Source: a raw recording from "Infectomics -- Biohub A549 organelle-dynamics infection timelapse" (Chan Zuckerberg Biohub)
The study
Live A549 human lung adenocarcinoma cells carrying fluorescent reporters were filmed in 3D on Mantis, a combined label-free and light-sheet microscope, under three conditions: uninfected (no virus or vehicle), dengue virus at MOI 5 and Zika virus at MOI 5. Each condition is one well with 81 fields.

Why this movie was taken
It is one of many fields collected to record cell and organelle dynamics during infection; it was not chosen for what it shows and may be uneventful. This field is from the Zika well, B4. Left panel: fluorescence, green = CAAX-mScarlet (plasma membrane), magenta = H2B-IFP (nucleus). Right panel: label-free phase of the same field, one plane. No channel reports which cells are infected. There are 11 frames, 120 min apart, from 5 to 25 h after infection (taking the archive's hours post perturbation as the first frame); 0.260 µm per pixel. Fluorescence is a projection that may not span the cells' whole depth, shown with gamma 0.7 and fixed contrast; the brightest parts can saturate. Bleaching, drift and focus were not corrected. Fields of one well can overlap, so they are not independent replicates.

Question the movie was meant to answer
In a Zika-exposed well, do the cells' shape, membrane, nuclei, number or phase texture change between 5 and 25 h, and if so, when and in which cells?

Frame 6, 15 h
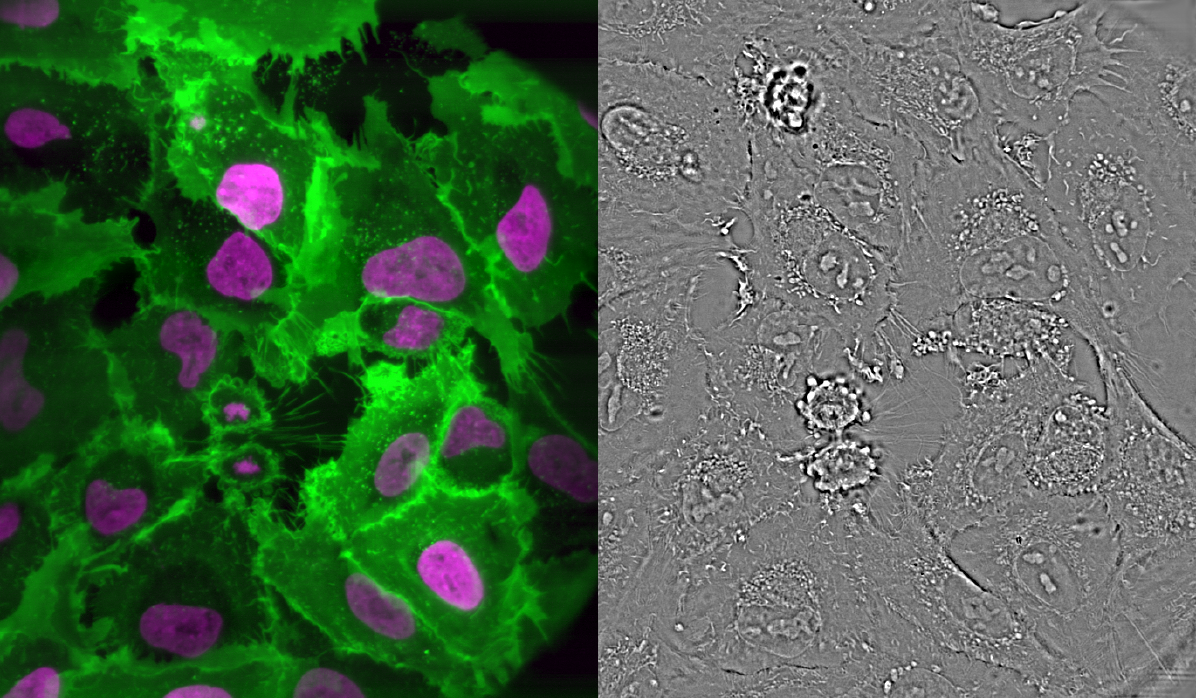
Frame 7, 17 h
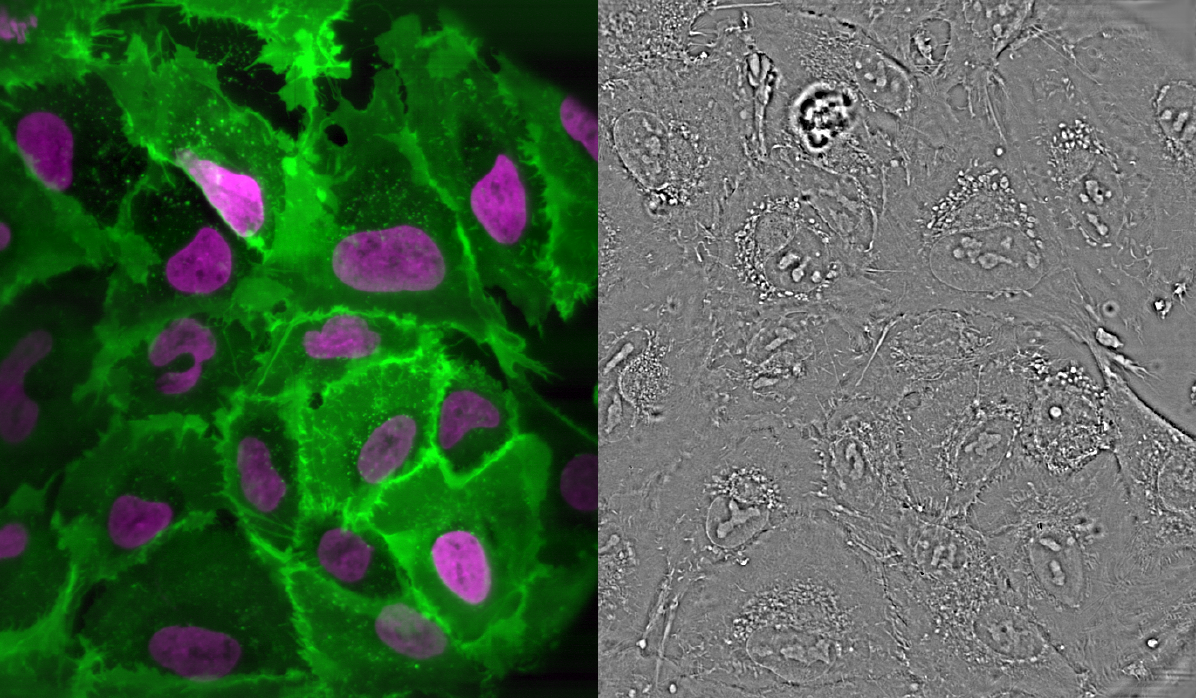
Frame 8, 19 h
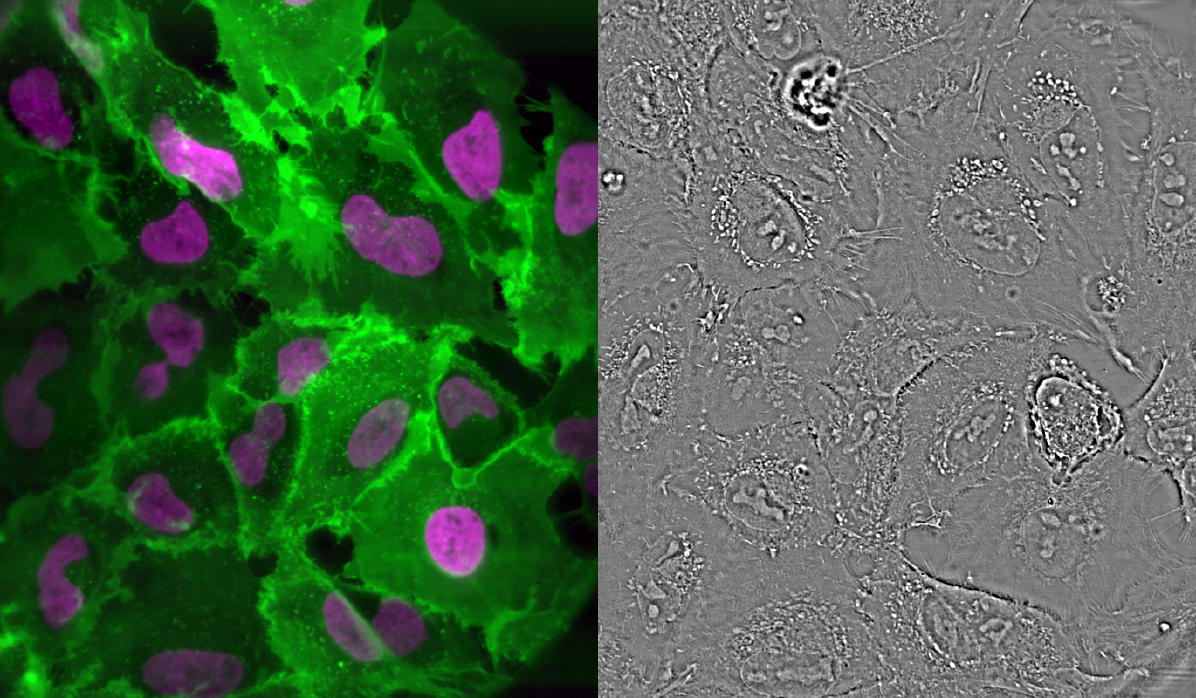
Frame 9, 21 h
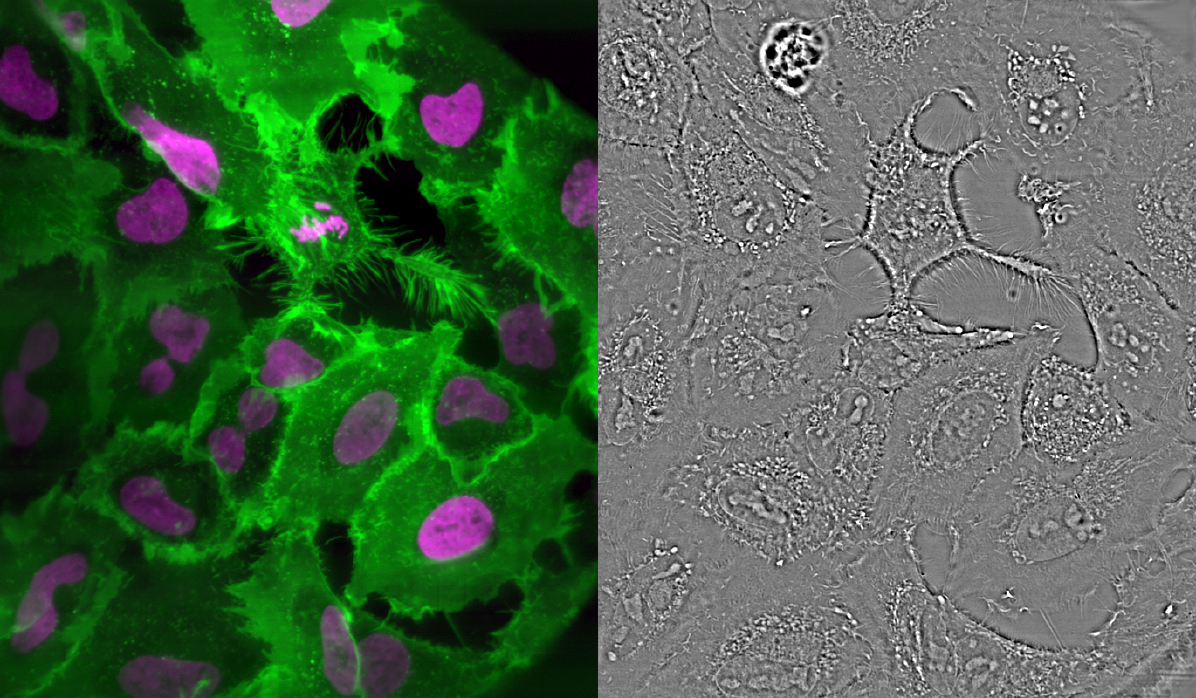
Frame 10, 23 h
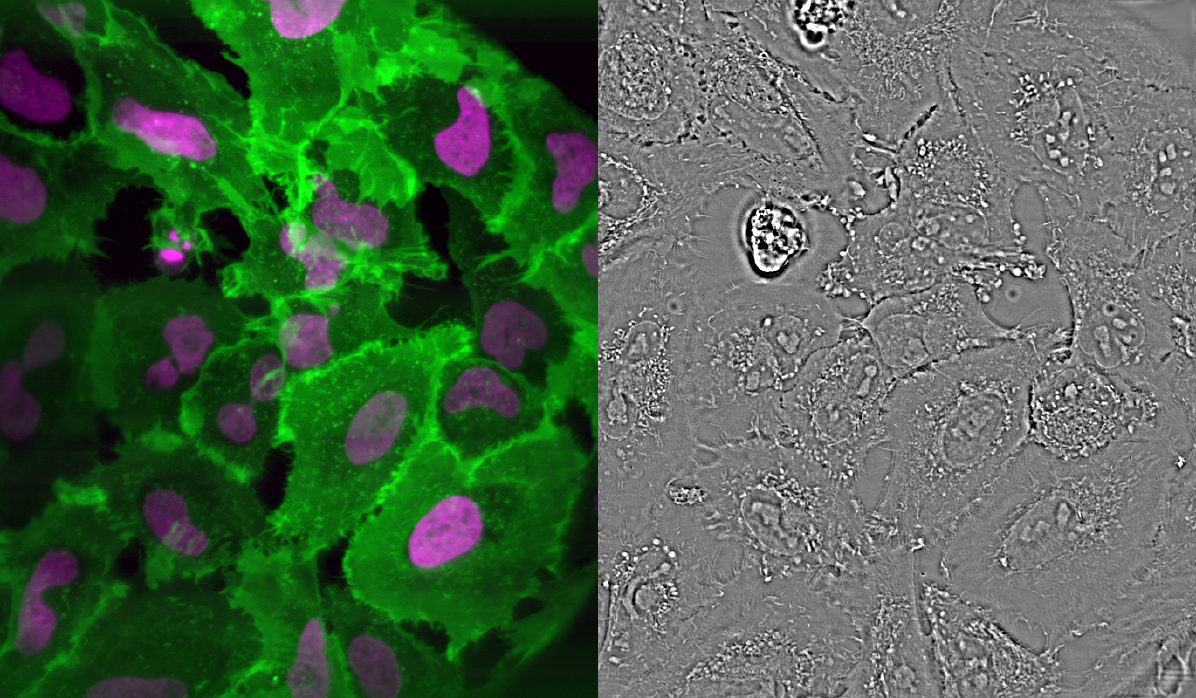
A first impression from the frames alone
Probable sisters take different paths: one flattens and moves, the other stays compact with a bent nucleus for 10 h. Seen: two compact granular cells are present at 15 h. By 17 h one has flattened and joined the sheet. The other keeps a bent nucleus around a granular zone through 25 h, with a thick phase rim at 19 h that later relaxes. Established: daughters elsewhere in this movie re-spread within about 2 h. Inference: sisters share genotype, age and the mother's exposure, so divergence could reflect unequal inheritance of organelles, viral replication membranes or adhesions, or merely different neighbours. Sister pairs give an internal control that unpaired nuclear counts lack.

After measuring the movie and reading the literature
Likely sisters differ: one nucleus bends, one doesn't
In one probable sister pair in a Zika-exposed well, one cell kept a bent nucleus around a grainy patch for 10 hours while the other did not, but 1 of 4 uninfected pairs also diverged, no marker shows infection, and bent nuclei are already known in Zika-infected cells.

What cannot be tested comes first: nothing marks infection or organelles, and at 2 h spacing the division itself is not seen. The cause of any sister difference is therefore untested. The comparison that would matter, many Zika pairs against many uninfected pairs, was not done; I have 1 Zika pair, and 1 of 4 uninfected pairs also diverges, for no more than 4 h.

Sisterhood is inferred, about 70%. A dim 13 h cell is replaced at 15 h by a bent nucleus in nearly the same place and a second nucleus 30 um away. H2B goes from 896 to 449 plus 551 while neighbours keep theirs. Falls this large occur in 5 of 323 unambiguous links, and four uninfected divisions balance at 0.86-1.13. Against this, the two later differ in H2B by up to 1.7-fold, more than the uninfected pairs, the granular zone below the nucleus precedes the supposed division, and a visible telophase balances only one frame later.

The difference itself is seen. One nucleus goes from solidity 0.92 to 0.87 with coarse phase texture; the other stays at 0.94-0.97, smooths within 2 h and moves about 23 um net against 6.6 um. The solidity gap (0.05-0.08 after 15 h) partly overlaps that of uninfected pairs (0.01-0.06). 'Compact' as smaller fails: the bent cell is equal or larger at 19-23 h and slowly spreads. The projection could distort H2B totals and rim height, but hardly a bend that fluorescence and phase share over six frames.

Whether the look reflects Zika is uncertain, about 50%. Late detections combining bend and coarse texture are 33 of 209 in three Zika movies and 8 of 251 in three uninfected ones. Four of the 33 are this cell, the cut-offs were set after seeing it, cells are recounted and there is one well per condition. One uninfected field (7/94) comes close to one Zika field (7/60), where the look is already present at 5-11 h (4/29). One other Zika movie shows it clearly by eye.

PMC8699624 already describes a bean-shaped nucleus beside the Zika viroplasm, and PMC13288479 one-sided clustering in A549. The source has no paper. What remains new is one inferred discordant pair. It would take many pairs filmed every few minutes with infection and ER markers, in both conditions, to say more.

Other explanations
1) Ordinary post-mitotic variation, nuclear lobing or crowding, no virus (about 40%). For: 1 of 4 uninfected pairs diverges, with a small daughter, bent then split nucleus and a phase rim that eases; lobed nuclei are common in that field. Against: that pair was followed only 4 h and looks smoother in phase; one uninfected pair stays oval and alike for 10 h.
2) Not sisters; G is the undivided 13 h cell that compacted (about 30%). For: same place, a granular zone below the nucleus before and after, mean H2B falls 0.290 to 0.207, P/G H2B unequal. Against: integrated H2B halves and P has no other source.
3) Unequal inheritance of replication membranes or organelles (about 7%). Untested: no ER, virus or organelle label and no frame in mitosis.
4) Projection or focus artefact: below 5% for the bend (fluorescence and phase agree over 6 frames); more likely for the 19 h rim alone.

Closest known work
Nearest: PMC8699624 (opened, passages). Zika in SNB19 cells: ER significantly reorganised into a viroplasm in 79% of infected cells at 24 h p.i. (23% at 12 h), nucleus typically bean-shaped beside it. Same: timing and concave nucleus. Differs: cell line, stained viroplasm, no sister comparison in the passages read. Left as new: only one inferred discordant pair, cause unknown.
PMC13288479 (opened, abstract-level passages): Zika and West Nile replication vesicles cluster on one side of the nucleus in A549.
PMC10754076 (opened, passages): live imaging of Zika compartments converging beside the nucleus.
PMC13517270 (opened; my search words gave no match): Zika NS3 and replication compartment.
PMC12322191, PMC12706016 (not opened): unequal mitochondrial inheritance and sister fate, no virus. PMC6039982 (not opened): A549 pedigrees under a toxin.
Searches 29, 33, 39 returned no paper on discordant Zika-infected sisters.

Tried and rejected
Undivided-cell reading: weakened, not excluded. Area divergence: measured, not supported. Phase texture alone as an infection mark: rejected (27.7% of late detections in one uninfected field; 22-37% in Zika). Nuclear bending alone: rejected (28.7% in that field; 30-36% in Zika). Needed but not run: many Zika sister pairs against many uninfected pairs; neighbour density; dengue (open limit used). Cannot be run here: infection status, organelle inheritance, direct view of the mitosis at 2 h spacing.

